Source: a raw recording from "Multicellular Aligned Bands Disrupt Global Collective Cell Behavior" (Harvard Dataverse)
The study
The authors confine primary pig aortic valve interstitial cells to microcontact-printed circular collagen islands, nominally 400 µm across, on polyacrylamide gels of about 20 kPa, and study how the cells behave collectively. Cell type is inferred from the paper; the files are unlabelled.

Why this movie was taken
It is one of many untreated islands, in standard medium (DMEM, 10% FBS), revisited about daily. It is sample 29, island 2; islands N-1 and N-2 are crops from one camera field, not two dishes. Grey is 10x phase contrast, about 1 µm per pixel (inferred); there is no fluorescent marker. Four frames: culture days 1, 2, 3 and 4, at 0, 27.4, 50.8 and 80.1 h; day 1 is about 24 h after seeding. Single cells cannot be followed between frames. The island was relocated and cropped each day, so position, focus and contrast vary; black margins lie outside the camera field. Each frame was divided by its smoothed background, then given one fixed contrast. Per the paper, medium was changed every 48 h and a caspase dye (not shown) was added before imaging.

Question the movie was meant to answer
How do the cells on an untreated, confined island look and arrange themselves from culture day 1 to day 4?

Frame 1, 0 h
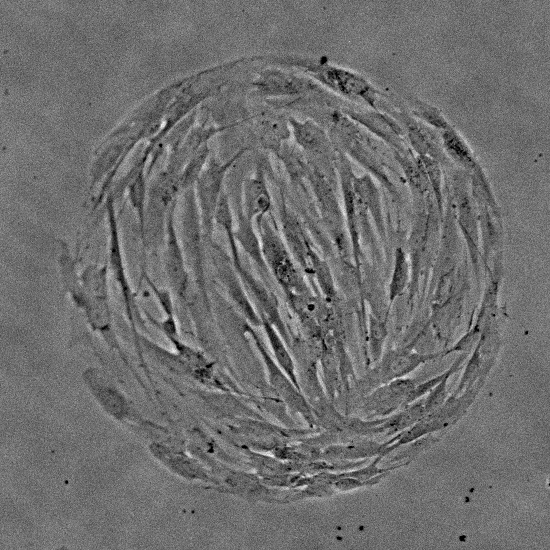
Valvular interstitial cells are the fibroblast-like cells that maintain the collagen-rich matrix of the aortic valve. They grip collagen through integrins, pull on it with actomyosin and can become contractile myofibroblasts. Here they can attach only to a printed collagen disc on a gel of about 20 kPa, stiff enough in other work to favour that activation (valve and other fibroblasts activate above roughly 10 kPa, PMC3396623). The boundary therefore sets both where cells can spread and where their collective tension must be balanced. With no drug added, the series asks how the population organises itself over four days.

About a day after seeding, the cells already form a nearly continuous, well-spread layer, and the surrounding gel is essentially bare. Rim cells lie along the edge, probably because spreading and stress fibres are guided by a border they cannot cross. Interior cells instead form a band of parallel spindles. Elongated cells packed side by side tend to align, but a disc cannot satisfy both rules everywhere; the two orientations clash at both ends of the band, most abruptly toward the lower rim, giving two half-integer orientational defects about two thirds of the way out. The left to lower-left flank is notched, some 20 µm short of the circle followed by the rest of the rim. Cells there reach that circle without crossing it, so the flank looks incompletely covered rather than poorly confined. Granular cells and one small round body are present, but phase contrast alone cannot establish death or myofibroblast identity.

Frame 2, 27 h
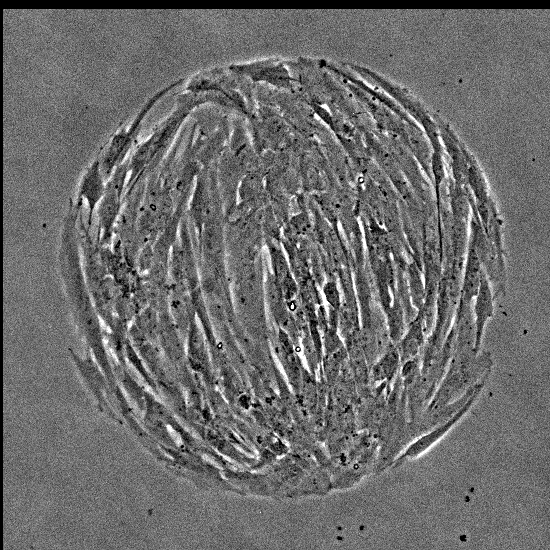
The cells have kept a continuous layer and extended it over the left to lower-left flank, where the edge was notched, so I see no sign of retraction. Particles on the gel hold their positions, so the change is the cells' own: the layer now follows a nearly smooth circle and covers about 99% of the disc, against 97% a day earlier. That supports the reading that this flank was printed collagen still being covered. Spreading, migration or division could have closed it.

The interior spindles keep their shared axis to within about 10°, but the field has reorganised. Many now run almost to the lower rim, replacing much of the crosswise layer there, while cells along both sides curve with the border. The lower mismatch has moved outward, from about 0.65 to 0.85 of the island's radius, and the upper one probably shifted outward too, though less. Neighbours may have realigned through contact and tension. Dark granules and small refractile bodies are more numerous; debris, stress or some cell death could explain them, and sharper contrast may exaggerate them.

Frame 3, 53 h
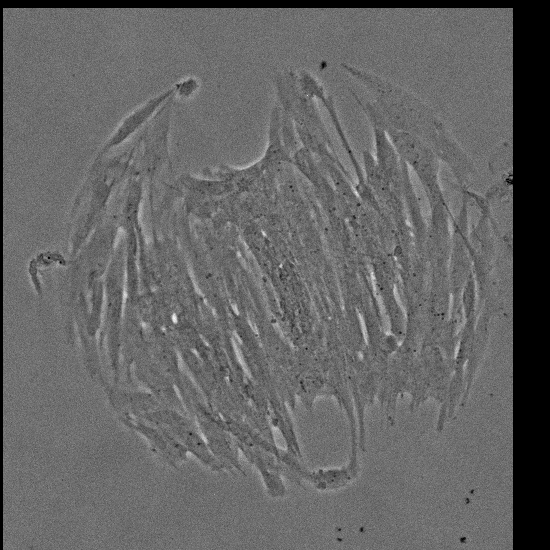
The cells have lost their hold on much of the upper and lower rim, so the continuous layer of day 2 is now breached while most of the sides stay attached. Gel particles have not moved, so the cells really have withdrawn. The bare areas lie mainly at the two ends of the spindles' shared axis, where aligned contraction would pull hardest on the last adhesions. Their edges bow inward between points still holding, including tapered cells and a strand looping across the lower gap, the shape expected of a sheet under tension. Slits between neighbouring spindles suggest that side-to-side contacts are also giving way.

My best guess is that collective actomyosin tension exceeded adhesion to the collagen. Cell death, peeling of the collagen or disturbance at a medium change could contribute, and daily images cannot show whether release was sudden. Fewer dark granules stand out, though the softer contrast makes that weak evidence about cell health.

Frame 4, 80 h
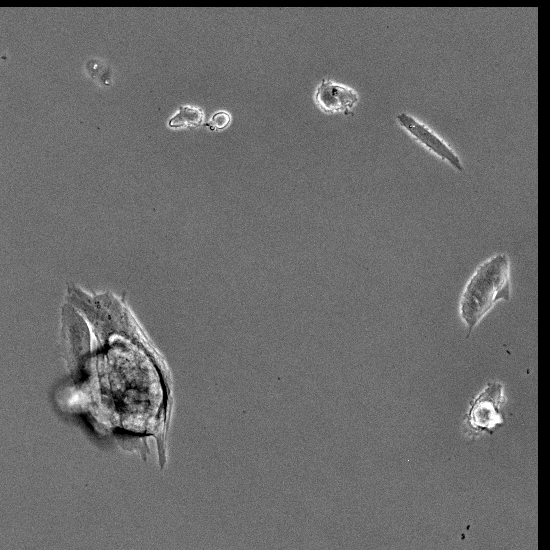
The sheet has collapsed: the disc's interior is bare, and the only large remnant is one compact mass straddling the left to lower-left border, covering little more than a tenth of the disc. The mass is thick enough to blur out of focus, so cells are piled up rather than spread, though its thickness is unknown and I cannot say what share of the cells it holds. Flattened cells still anchor it, and a band stretched around its inner face runs to tapered tips, which suggests that tension persists.

The breaches of day 3 fit the start of this collapse. Once some adhesions let go, the remaining ones probably carried more load until the opposite side released too, much as in tissue dewetting. In other work, confined rat fibroblast sheets on soft substrates also retract and aggregate, driven by contractility and cell-cell adhesion, but toward the island's centre (PMC8478414). The one-sided end point here suggests the left to lower-left attachments outlasted the rest. A few separated cells remain at the former rim: one is a spindle parallel to it and another is flattened with a tapered tip, while others are rounded and refractile, perhaps detaching or dying. One faint body lies clearly outside the old border, on bare gel.

Contraction remains my best explanation, but peeled collagen, death or a medium change could have helped. Some cells may have washed away, and the 29 h gap hides the speed.

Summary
Valvular interstitial cells grip the printed collagen and pull on one another, so an island lasts only while adhesion can carry its collective tension. At 0 h (culture day 1) they form a nearly continuous sheet, with parallel spindles inside and cells along the rim. By 27 h they have filled the notched left to lower-left flank, and the spindles reach nearly to the lower rim. At 51 h large parts of the upper and lower rim have let go while most of the sides hold, and coverage of the disc falls from about 99% to 86%; inward-bowed edges and tapered attachments suggest tension. By 80 h the interior is bare and the main remnant is a thick, still-anchored mass on the left to lower-left flank.

Matching gel particles shows that the day 4 crop is shifted and turned by about 2°. Correcting for this puts the scattered cells on or just inside the former rim, except one faint body about 70 µm outside it. Contraction overcoming adhesion is the likeliest cause, but force was not measured, and collagen loss, death or handling could have contributed.

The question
This untreated island fills in, stays aligned, then fails. On days 1 and 2 (0 and 27 h) the cells form a confined sheet of aligned interior spindles and border-following cells. On day 3 (51 h) the sheet is still aligned but has detached at both ends of its main axis. On day 4 (80 h) it has collapsed into one eccentric aggregate with a few rim cells left behind.

The movie answers clearly how this island looked and was arranged, but only partly how untreated islands behave. Three sibling untreated islands differ in outcome: 25-1 shrank to a bridge by day 4, 16 lost rim but stayed largely spread, and the smaller 17-1 was still whole. Daily sampling also hides whether release was gradual or sudden, and phase contrast cannot establish the cause, cell fate or myofibroblast state.

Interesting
1. The sheet first lost its rim at the ends of the spindle axis (51 h), near the two places where interior and rim orientations had clashed. Islands 25-1 and 16 also opened mainly at their axis ends. Aligned stress may select where adhesion fails; the geometry is clear, the cause moderately likely. All three axes point nearly the same way in the field, so a shared disturbance such as flow at a medium change is not excluded. Compare axis and breach angle over many differently oriented islands, with traction microscopy and low-dose blebbistatin.

2. Part of the flank left incomplete on day 1 lies within the region that kept the mass on day 4, although the gap just above it does not. Newer attachments may have carried less load or held better, or this is chance; my confidence is low. Time-lapse with paxillin and traction imaging, over many islands, would tell.

3. The remaining scattered cells lie mostly on the former rim and the interior is bare (80 h). Rim cells may adhere more strongly or couple weakly to the sheet, or interior collagen may have been stripped; the pattern is clear, the reason uncertain. Image labelled collagen before and after collapse, track rim cells, and reseed the bare disc.

